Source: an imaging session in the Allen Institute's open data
# A see-saw between deep and superficial inhibitory neurons in the visual cortex of a mouse that stops working

After about 35 minutes of a visual task, this mouse gave up. It mostly sat still while the same gratings went on flashing, and a group of inhibitory neurons near the surface of its visual cortex became more active. Every couple of minutes a free drop of water roused the animal. Those cells then typically fell quiet for half a minute or so, while deeper cells rose. One small, deep group opposed them even while the mouse was working.

That group stands out for a second reason. It makes up only 8% of the inhibitory cells, yet it holds the cells that respond strongly while a grating is on the screen. Most of the others were more active in front of a blank screen than during the task. These observations, from one hour in one mouse, suggest that a stream of familiar gratings shifts inhibition from one set of cells to another, and that the animal's state sets how far it shifts.

## The circuit and the experiment

Cortical inhibitory neurons inhibit each other as well as the excitatory pyramidal cells. From other work, parvalbumin cells act near the pyramidal cell body. Somatostatin cells act on the dendrites and also inhibit most other interneurons. VIP cells inhibit somatostatin cells and are inhibited in return. Layer 1, the outermost tenth of a millimetre, has its own interneurons, including neurogliaform cells, which control the dendritic tips where feedback from other areas arrives.

Here all these classes carried the calcium indicator jGCaMP8s, so any class name given to a recorded cell is a guess. The recording followed 812 inhibitory cell bodies in primary visual cortex, about 9.5 times a second. They lay in eight planes, each 400 µm wide, from 36 to 305 µm deep, covering layer 1 and layer 2/3. Activity is given as a percentage of each cell's baseline fluorescence, and response times are good to about 30 ms.

The mouse, thirsty and head-fixed, was at an early stage of training in change detection. A vertical or horizontal grating appeared for 250 ms every 750 ms, with grey in between, 4,804 times in all. A lick just after the orientation changed earned water, and the first five changes were rewarded for free. In the first 35 minutes, the working period, the mouse caught 63 of 80 changes (79%) and licked to 24% of comparable unchanged flashes. In the idle period that followed it caught 11 of 136 (8%). It fidgeted on its wheel but hardly ran. Arousal is inferred here from this fidgeting and from licking.

## A few cells follow the grating, and the rest beat in time

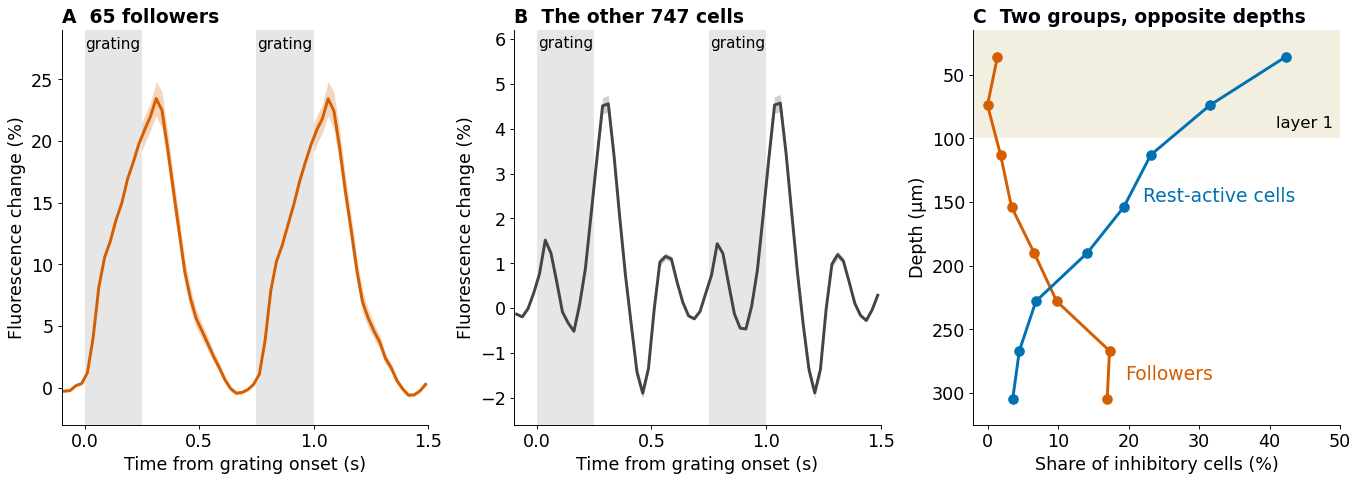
**A small, deep group carries the sustained response.** Sixty-five cells, called followers here, rose clearly while the grating was still on (panel A). They began about 50 ms after onset, climbed throughout the flash and peaked at about 23% shortly after it ended. They are the tail of a continuum: stricter or looser definitions give 44 to 129 cells. Membership was stable, however, and 62 of the 65 identified during work qualified again in the idle period. Followers made up 17% of cells in the two deepest planes, but only one of the 163 cells in layer 1 (panel C).

After a somewhat larger response to the first flash of a run, they did not tire. Their response to a vertical grating was 21% on the fourth and fifth flashes, and still 21% after more than forty. It was 21% in the first ten minutes and 24% in the last ten.

The best guess is that many followers are somatostatin cells. That class is known to respond strongly to large stimuli (Bugeon et al., 2022), and to become more active as a grating grows familiar, while parvalbumin cells disengage (Hayden et al., 2021). Excitatory synapses onto somatostatin cells also strengthen during a burst of input, which could help sustain the climb.

**The other cells beat three times per flash.** The remaining 747 cells had a much smaller and differently shaped response (panel B). Their mean activity peaked about 50, 300 and 550 ms after onset, a 4 Hz rhythm locked to the flashes. The middle peak was the largest, at about 4.5%. Immediate responses to the grating's appearance and disappearance cannot account for all three: the middle peak began to rise before the grating vanished, and the third came when nothing on the screen had changed for 300 ms.

The rhythm was detectable, in a common phase, in 91% of these cells. Its amplitude grew from 0.9% in the top plane to 2.0% in the deepest. It was larger in the motionless mouse than in the working one (1.9% against 1.4%), so licking does not produce it. It may also build with repetition. It was only 0.6% over the first 40 flashes of the session, and it dipped from 1.8% to 1.4% on the flash where the orientation changed, allowing for the overall rise on that flash. The surrounding mesh of inhibitory axons and dendrites, the neuropil, beat in the same way, so some of the rhythm in any one cell may be borrowed light.

Familiar stimuli are known to evoke oscillations near 5 Hz in this area (Gao et al., 2021). A plausible mechanism here is alternating inhibition and rebound in the loop between cortex and thalamus. Both the flash and the gap last a whole number of 4 Hz cycles, so the task may push that loop in time with its own swing. But a prompt peak and a single rebound 250 ms later, after both the appearance and the disappearance, would also give three peaks with the largest in the middle. With only one flash rate, the two accounts cannot be separated.

## Most inhibitory cells are more active without the gratings

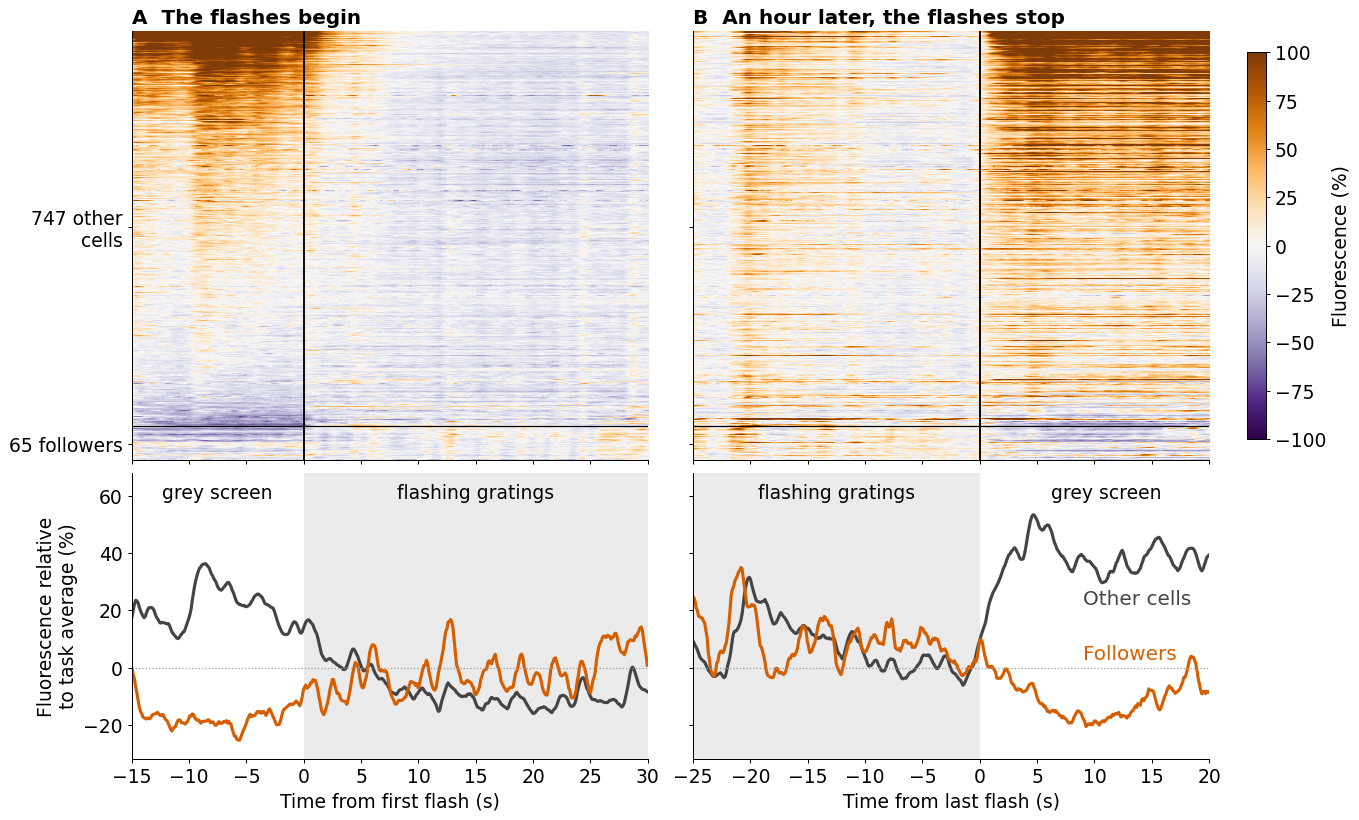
The screen stayed grey for 20 seconds before the task and 20 seconds after it. In the upper panels each row is one cell, in the same order on both sides.

When the flashes stopped, the cells outside the follower group rose within a few seconds to a mean of 39% above their task average (median, 26%), and stayed high until the recording ended. Of these 747 cells, 88% were above their own task average. Almost half of all cells (46%) were more active than in any equally long stretch of the preceding hour. The 160 most strongly released cells roughly doubled in brightness, and 135 of them lay within 200 µm of the surface, against 57% of all cells. The followers did not join in. They fell by about 12%, although that fall depends on allowing for neuropil light.

Movement does not explain the rise, because the mouse did not lick and moved the wheel less than its task average. Surprise at the ending is unlikely to be the whole explanation either. Largely the same cells had been high before the first flash, an hour earlier (rank correlation across cells, 0.73), and they sank over the first ten or so flashes. The mouse was moving vigorously during that opening period, however, and it settled just as the cells sank. Arousal may have contributed at both ends.

Activity on grey kept only part of the task's structure. The pattern of which cells fluctuated together matched the working pattern with a correlation of about 0.2, against 0.44 to 0.58 for equally short samples of the idle period. Power near 4 Hz fell to about a quarter.

The flashes therefore appear to hold much of the inhibitory population down, and the half-second gaps are too short for it to recover. VIP cells are known to be suppressed by high-contrast gratings (Millman et al., 2020) and by familiar images, and to ramp up when an expected image is omitted (Garrett et al., 2020). They are good candidates for the most strongly released cells. The release here is too widespread to belong to one class.

## The see-saw

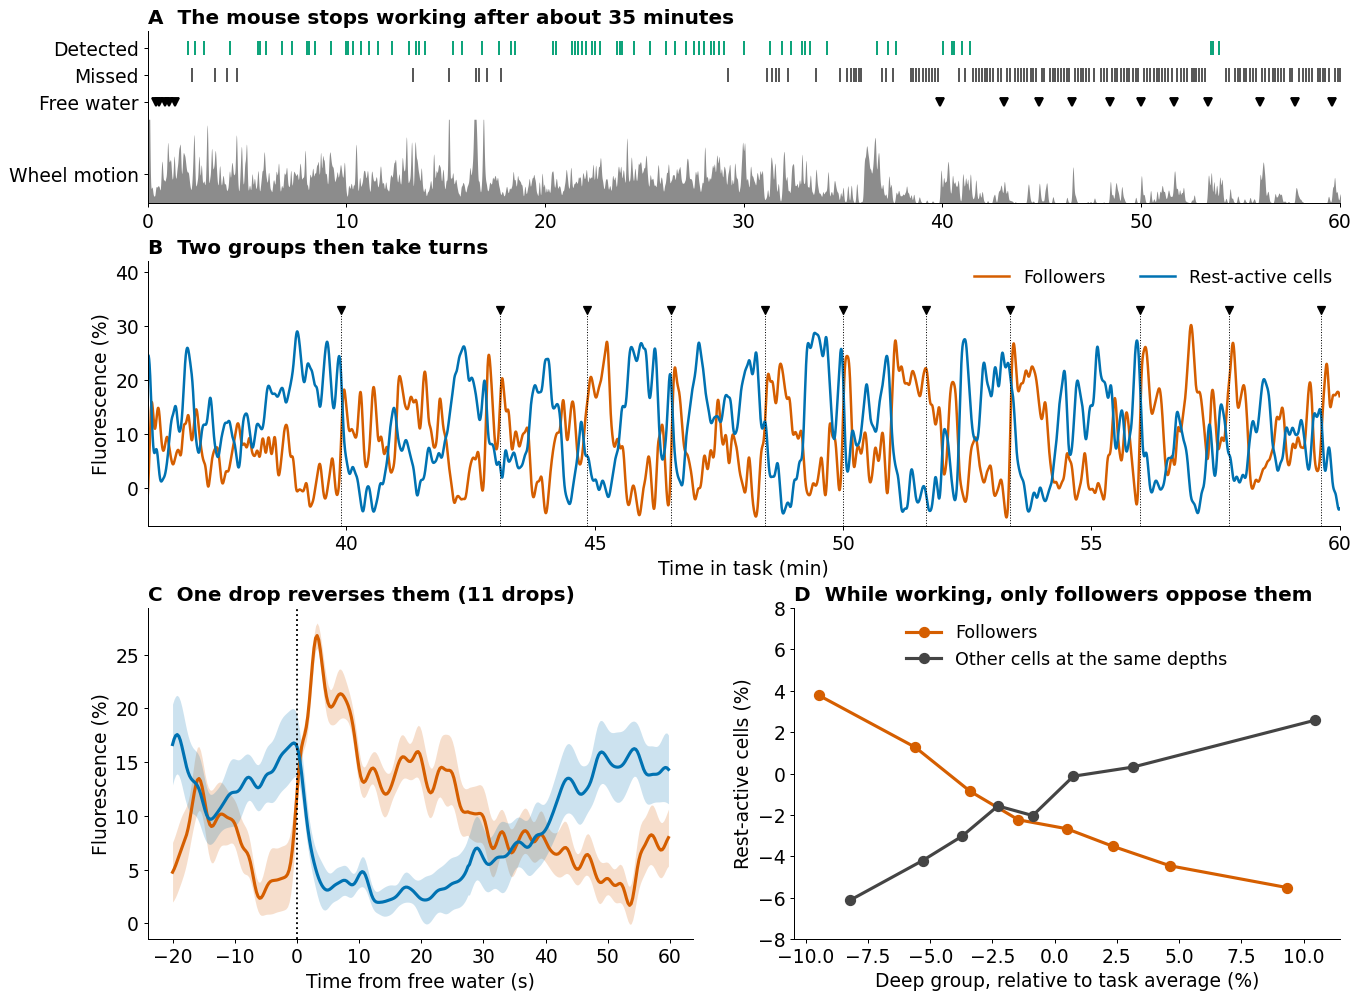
**A superficial group is most active at rest.** Once the mouse stopped working, it alternated between stillness and bouts of fidgeting (panel A). More than half of the cells rose with movement, including 51 of the 65 followers. But 133 cells did the opposite. These rest-active cells made up 42% of the top plane and only 4% of the two deepest planes, the reverse of the followers' distribution. In the idle period the two groups took turns, for tens of seconds at a time (panel B).

The task supplied a test. After every ten consecutive misses it delivered a free drop of water, eleven times in all. The rest-active cells fell by 10% on average (95% interval, 7 to 13%). They fell clearly after nine drops and barely after the other two, when the mouse was already fidgeting and they were already low. The followers rose after the same nine, by 9% on average over all drops (panel C), and other cells at their depths rose about as much. Changes of grating without water had no such effect.

The first bout of licking lasted about two seconds, but the mouse went on fidgeting for about half a minute. The rest-active cells recovered as it settled. Their average took 40 to 50 seconds to return, and single recoveries ranged from about 20 seconds to more than a minute.

The fall is unlikely to be optical. It was present in the cells' uncorrected fluorescence, while the neuropil around them stayed level. Within layer 1, 59 rest-active cells were intermingled with 47 cells that rose with movement.

The main layer 1 class is on average more active in alert states, yet here the top plane as a whole became less active when the mouse was roused. There is a precedent: one subtype of neurogliaform cell is most active in the quiet, synchronised state (Bugeon et al., 2022), and it is a candidate for the rest-active cells. Rest alone is not what these cells need, since 80% of them were also above their task average on the final grey screen. One reading is that arousal reaches them by two routes, a direct excitation and an indirect inhibition, and that the inhibition wins when gratings are present.

**The followers could supply such an inhibition.** In the idle period, any two groups with opposite relations to arousal would alternate, and other deep cells also opposed the rest-active cells then. The working period is a better test, because it played no part in identifying the rest-active cells. There too they fell when the followers rose, with a correlation of −0.44 over spans of three seconds. Other cells at the followers' depths went the opposite way, at +0.42 (panel D). Chance values stayed within about ±0.16.

The opposition remained after allowing for orientation, licks, rewards and wheel motion (−0.49). The followers led by about a second, though slow calcium signals could create part of that lag. Raw fluorescence shows no opposition (about +0.1), probably because shared neuropil light hides it. It reappears when that light is held constant (−0.40), and weakly in the raw signal of the brighter cells (about −0.2).

A known connection would produce this. In auditory cortex, somatostatin cells strongly inhibit the NDNF-expressing interneurons of layer 1 and receive little inhibition back (Abs et al., 2018). If the followers are somatostatin cells, rousing the mouse would hand control of pyramidal dendrites from layer 1 cells to the deeper cells that track the stimulus.

Two results limit that reading. The followers were about 6% more active during vertical gratings, and the rest-active cells were 2 to 3% lower then, but the remaining cells were also lower, by about 1.5%. And across the non-followers, how much a cell opposed the followers only weakly predicted its release on grey (rank correlation of magnitude 0.14). A common input with opposite effects on the two groups remains possible.

## Orientation and change

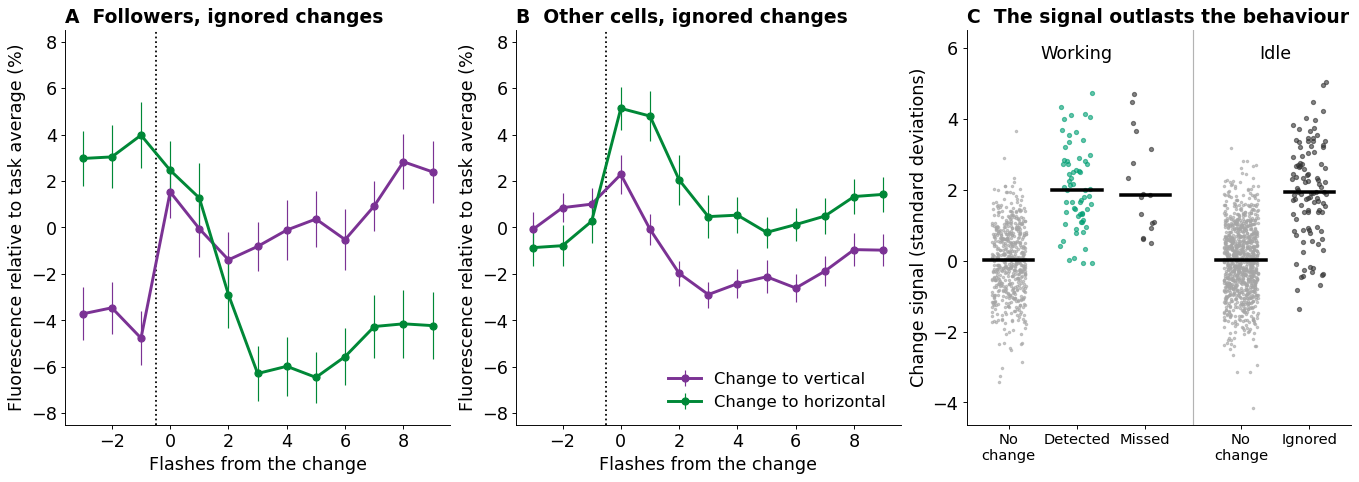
**The followers lean towards vertical, and the others towards horizontal.** Among followers with a reliable preference, 37 preferred vertical and 8 horizontal. Among the other cells the balance was reversed, about 100 to more than 200. Preferences held from the working to the idle period (correlation, 0.79), and the population identified the orientation on 99% of later flashes from patterns seen during work.

The two directions of change were also unequal. Panels A and B show 103 changes that the idle mouse ignored, with no licks or water to complicate them. A change to horizontal lowered the followers over about three flashes and lifted the other cells by 4.9% at once. A change to vertical raised the followers and lifted the others by only 1.3%.

While working, the mouse had a matching bias. It caught 36 of 40 changes to horizontal and 27 of 40 changes to vertical (p = 0.03). It is tempting to think that leaving the followers' preferred grating releases the circuit and makes the change more conspicuous. But the other cells rose before the followers' calcium had fallen much, and one small patch of cortex need not represent the whole area. The link to behaviour is a guess.

**The change signal survives the loss of interest.** In about the first third of a second after a flash, the population's pattern told a change from a repeat. On a scale where 0.5 is chance and 1 is perfect, it scored 0.91 for changes the working mouse caught and 0.91 for the 17 it missed. It scored 0.87 for changes the idle mouse ignored (panel C), and 0.83 when the wheel was motionless. The same signal hardly predicted mistaken licks to unchanged gratings (0.52).

The mouse's success thus fell tenfold while this evidence of change weakened only slightly. The signal probably arises because a new orientation recruits excitatory inputs that have not adapted. The failure to act on it most likely lies in motivation or in circuits downstream, although the pyramidal cells that carry the cortex's output were not recorded.

## Depth matters more than sideways distance

Inhibitory cells shared their flash-to-flash fluctuations across the whole field. During work, two cells in the same plane had a mean correlation of 0.24 when less than 50 µm apart, and still 0.22 when more than 300 µm apart. Vertical separation cost much more. For cells roughly above one another, the correlation fell from 0.23 in adjacent planes to 0.14 across 270 µm. Most of this shared fluctuation was also in the neuropil, but the contrast between depth and sideways distance remained without it. Close neighbours were no more alike in orientation preference than distant cells, and the opposition between followers and rest-active cells did not weaken with sideways distance.

This probably reflects cell types and inputs that are arranged in layers but spread widely within each layer. In this patch of cortex, a cell's depth said a good deal about whether it would follow the grating or rise at rest, and its sideways position said little. Molecular identification of the same cells would test the central guess, that the followers are somatostatin cells and that their superficial opponents are the layer 1 cells they are known to inhibit.

